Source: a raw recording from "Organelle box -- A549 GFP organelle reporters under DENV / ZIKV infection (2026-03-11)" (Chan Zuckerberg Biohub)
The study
Live A549 human lung adenocarcinoma cells, each well carrying one GFP-tagged organelle marker, were imaged in 3D every 6 h on a spinning-disk confocal under dengue virus infection, Zika virus infection or no infection (two control wells). The collection pairs organelle reporters with label-free phase volumes across these conditions.

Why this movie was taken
It is one of nine fields with the EDC4 marker in the Zika-infected well, D5; it was not chosen for what it shows and may be uneventful. Left panel: GFP-tagged EDC4, a marker for P-bodies, as a maximum projection that may not span the whole cell depth (gamma 0.7, fixed contrast; the brightest parts can saturate). Right panel: label-free phase of the same field, one plane. 0.353 µm per pixel. Four frames, at 0, 6, 12 and 18 h after the first; virus was added a few hours before filming, dose not given. No channel reports which cells are infected. Cells can move, divide or detach unseen between frames. Bleaching, drift and focus are uncorrected. Fields of one well may overlap and are not independent replicates.

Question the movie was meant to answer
In a well given Zika virus, do the EDC4-GFP signal and the cells' shape, number or arrangement change over 18 h, and if so how, compared with uninfected fields?

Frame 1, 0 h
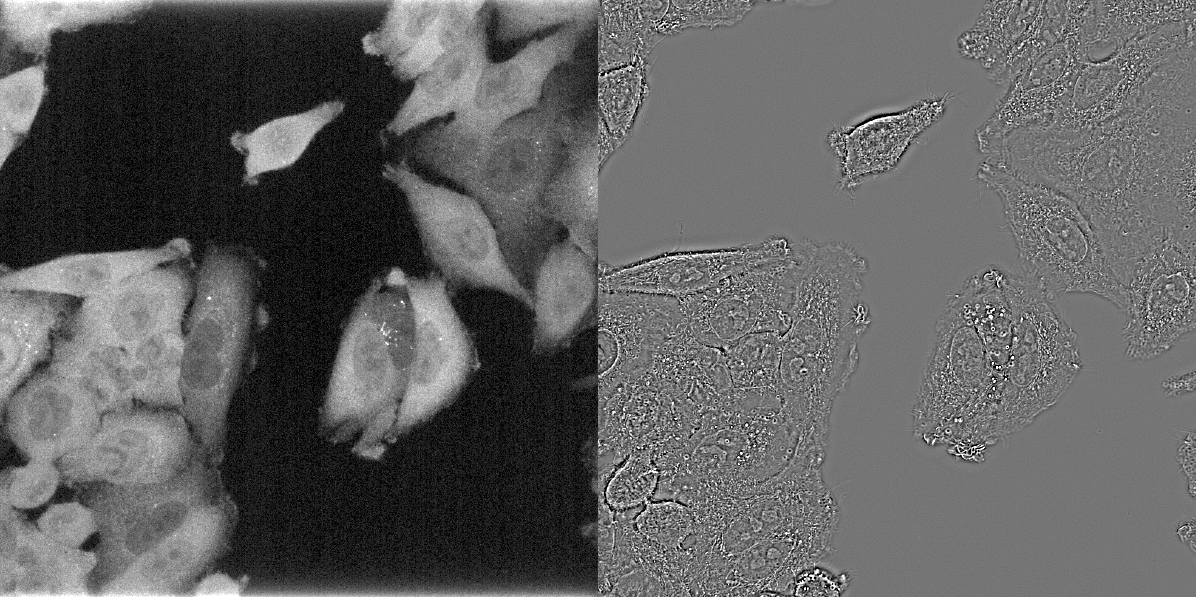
A549 cells constantly turn over their mRNA, and EDC4 is the scaffold that joins the decapping enzyme DCP2 to its activator DCP1. Once the cap is removed, XRN1 degrades the transcript. Most EDC4 normally works dispersed in the cytosol, while some condenses with repressed mRNA into P-bodies. Zika virus brings in a plus-strand RNA that replicates on ER membranes. In other work, flaviviral RNA fragments stall XRN1, and infection can reduce P-bodies or redirect their proteins. The experiment asks whether EDC4 redistributes and whether the cells later round up, detach or die.

At this point, a few hours after virus addition, EDC4-GFP is mostly diffuse in the cytoplasm and weaker in the nuclei, with small, sparse puncta that are probably P-bodies. Reporter level differs between neighbours, probably reflecting expression and cell thickness. A dim cell wedged between two brighter ones holds a tight cluster of bright puncta; because phase shows coarse granules there too, these could be P-bodies or autofluorescent lysosomal material.

Most cells are spread in epithelial islands around open substrate, with one isolated spindle-shaped cell and a few rounded ones, possibly mitotic or loosely attached. No widespread cytopathic damage is evident, but the frame cannot show which cells are infected.

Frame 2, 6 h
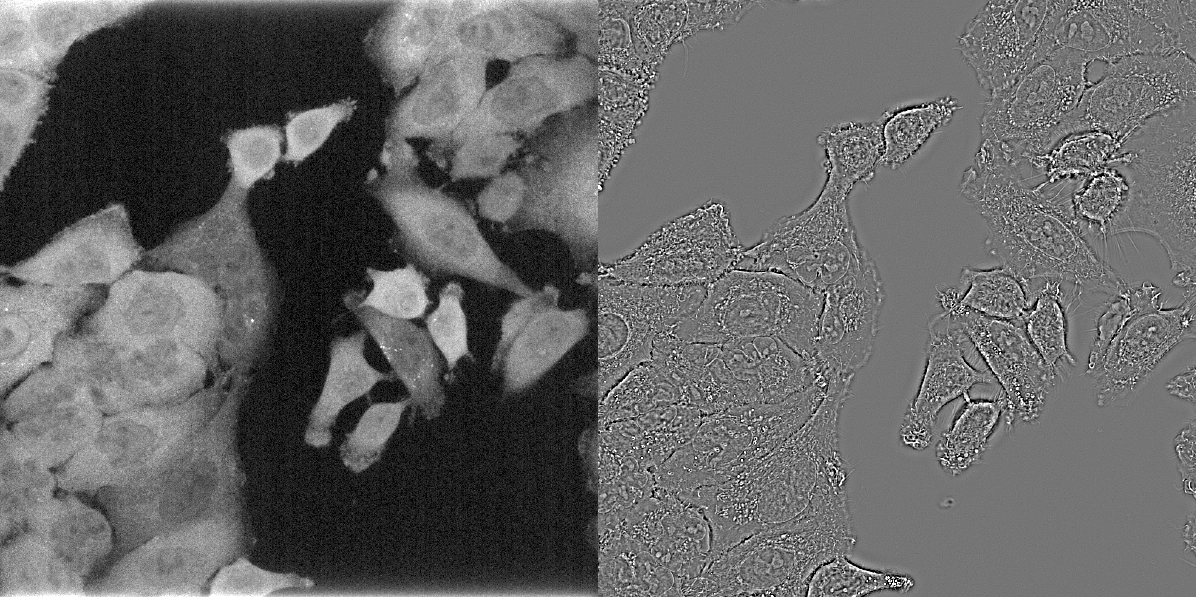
The A549 cells are still proliferating and moving, with no sign of collapse. The isolated spindle-shaped cell has been replaced by two small neighbours, and the two brighter cells flanking the dim one by four compact cells. In the right island, a broad dim cell has also given way to two rounded, ragged cells, with retraction fibres crossing the substrate it uncovered. Four divisions are the likeliest explanation, though mitosis itself fell between frames, and stress in the ragged pair cannot be excluded. The compact cells are brighter than most of the field, but no brighter than the cells they replaced: one pair matches the brighter flanking cell and the other lies near the dimmer one, as expected if daughters inherit their mother's EDC4-GFP level. At the left island's margin, a dim cell, apparently binucleate, has extended across open substrate to touch one of the new pair, while the rounded cells within that island are no longer evident, probably having respread.

EDC4 stays mostly diffuse. The dim, apparently undivided cell keeps about as many puncta, now weaker and strung out through its cytoplasm as it changes shape. That fits mobile P-bodies or lysosomes equally well. No field-wide gain or loss of puncta is clear, so a Zika effect on P-bodies is not evident here.

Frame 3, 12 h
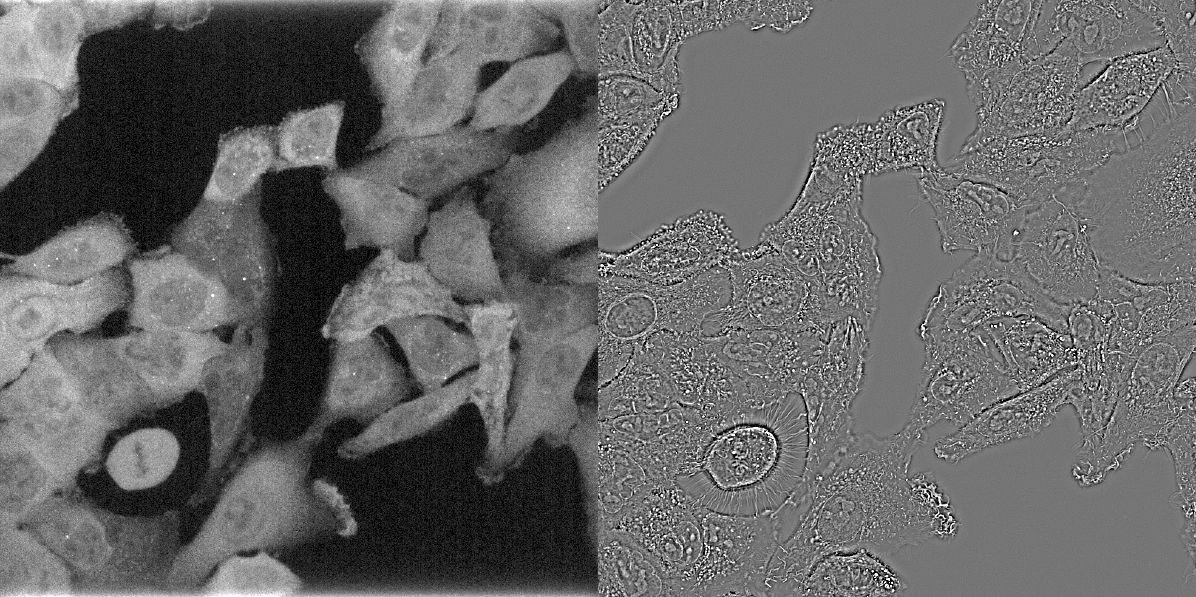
The A549 cells are still cycling and closing their open spaces, the opposite of a cytopathic collapse. In the left island one cell has rounded up into what looks like metaphase: EDC4-GFP fills its cytoplasm but is excluded from a central bar, probably the aligned chromosomes. Phase shows retraction fibres across the gap it left, keeping it tethered so it can respread after division. It has no detectable puncta, consistent with live imaging of human cells in which P-bodies disassemble before mitosis and re-form around cytokinesis [PMC3534667].

The compact cells of the central cluster have spread or elongated and joined the right island. Their EDC4-GFP has dimmed by more than the slight field-wide decline, probably because spreading thins them. The two compact right-island cells are no longer evident, so they probably respread rather than died. Below, a cell advances into open substrate behind a ruffled edge. The left island now touches its neighbours for the first time, through a thin tail from the central cluster that reaches this advancing cell and through one of the small pair higher up.

The dim cell's puncta are fewer and fainter, while its diffuse EDC4-GFP has risen by about a quarter since the first frame, against the field's trend. Its phase granules remain. EDC4 may be returning from P-bodies to the cytosol, but thickening or focus could contribute. Small puncta persist in several other cells, so one cell's change does not establish P-body loss from Zika.

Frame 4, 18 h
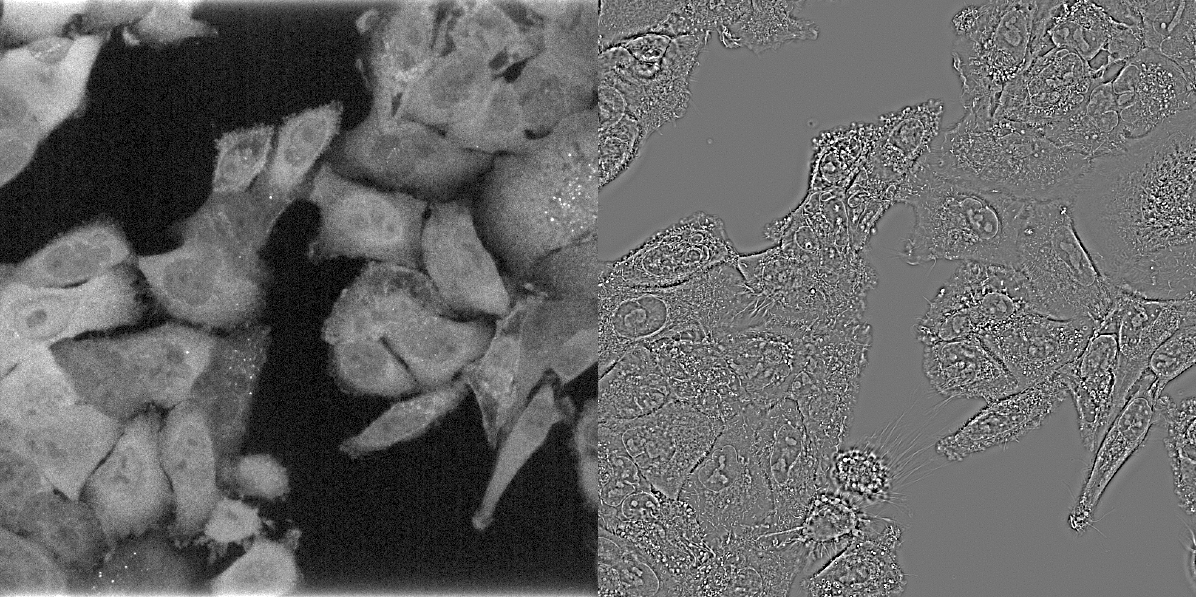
The A549 cells have completed another division and are strengthening one bridge between islands, so this field still shows no Zika-driven collapse. Where the metaphase cell sat tethered, two spread cells now lie side by side, almost certainly its daughters, with interphase nuclei and the gap filled. Neither has regained clear puncta. Below them, the broad advancing cell has given way to two small rounded cells, one still trailing long retraction fibres, and the thin tail that touched it is gone. They resemble the ragged right-island pair seen earlier, so they are probably another recent pair caught respreading, although early death or infection stress remains possible. Higher up, the contact between left and right islands has broadened.

EDC4-GFP remains mostly diffuse, and the number of bright puncta in the field has not risen. The changes are local and opposite. The once-punctate central cell, if followed correctly, has lost its clear puncta while its diffuse signal has kept rising. Puncta have become conspicuous in dim cells at the left island's margin and base. They have also appeared in the very large, flat right-hand cell, which is not dim. Phase granules have grown more prominent there too, so autofluorescent lysosomes are a real alternative to P-bodies, and focus could contribute. Without an infection marker, these frames support neither P-body loss nor a Zika-specific gain.

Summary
EDC4 scaffolds mRNA decapping, linking DCP2 to its activator DCP1; some of it condenses with repressed mRNA into P-bodies. Zika RNA replicates on ER membranes, and in other work flaviviral RNA stalls XRN1 and infection disrupts P-bodies [PMC3939463]. Throughout this movie EDC4-GFP stayed mostly diffuse in the cytoplasm, with sparse puncta in some cells. At 0 h the A549 cells formed islands around open substrate. By 6 h an isolated cell had become a pair, the two bright cells beside a dim, punctate one had become four compact cells, and a broad right-island cell had become two rounded ones, probably through four divisions. By 12 h the compact cells had spread and dimmed, the central cluster had joined the right island, the left island had made its first contacts with them, and a left-island cell had rounded into apparent metaphase. By 18 h two spread, probable daughters filled its gap, and the upper contact had broadened. Two ragged, rounded cells below were probably a recent pair, though stress or early death remains possible. The population kept growing and spreading.

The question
This movie answers partly. The cells changed shape and arrangement, and their number probably rose through division, with no cytopathic collapse. Cell cover rose from about 46% to 64% of the field, within the range of growth in three uninfected fields examined (41 to 66%, 63 to 90%, 35 to 48%). EDC4-GFP showed no consistent redistribution: bright puncta did not increase in number, one cell lost its puncta as its diffuse signal rose, and a few cells gained puncta at 18 h. The typical diffuse level fell about 14%, close to the 10 to 13% fall in the uninfected fields, so bleaching or spreading could explain it. No Zika effect is therefore evident here. In two other fields of the same well, a few cells at 18 h contained or bordered large EDC4-free spaces, not apparent in the three uninfected fields. These could be early vacuolation, which Zika causes in other cells [PMC6971992], or gaps between retracting cells. Few fields were compared, infected cells are unmarked, and virus was added before filming, so cause is not settled. Lack of damage here could mean few infected cells or too early a stage.

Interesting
1. The dim central cell gradually lost its puncta over 18 h while its diffuse EDC4-GFP rose by nearly 40%, against the field's decline. EDC4 may have left condensates for the cytosol, or the cell may have thickened or shifted in focus. The opposite trends are clear if it was followed correctly across 6 h gaps; the cause is uncertain. Full-depth imaging every few minutes, with DCP1A and LAMP1 staining and cycloheximide, which should dissolve P-bodies, would separate these.

2. The very large, flat right-hand cell, already at the field's edge at 0 h, carries dense phase granules and at 18 h many puncta. It could be polyploid, senescent or stressed by infection. Uninfected fields also contain large or flat, strongly punctate cells, so Zika is not needed to explain it. Its size is clear, its state a guess. DNA content, senescence-associated β-galactosidase and viral E-protein or dsRNA staining would test this.

3. The metaphase-like cell at 12 h lacks detectable puncta, and so do its probable daughters at 18 h. P-bodies disassemble before mitosis and re-form around cytokinesis in other human cells [PMC3534667]. Mitosis is nearly certain; dissolution is tentative, because bright cytoplasm or limited projection depth could hide puncta. Full-depth imaging every few minutes with a DNA dye and a second P-body marker would show when puncta dissolve and re-form.

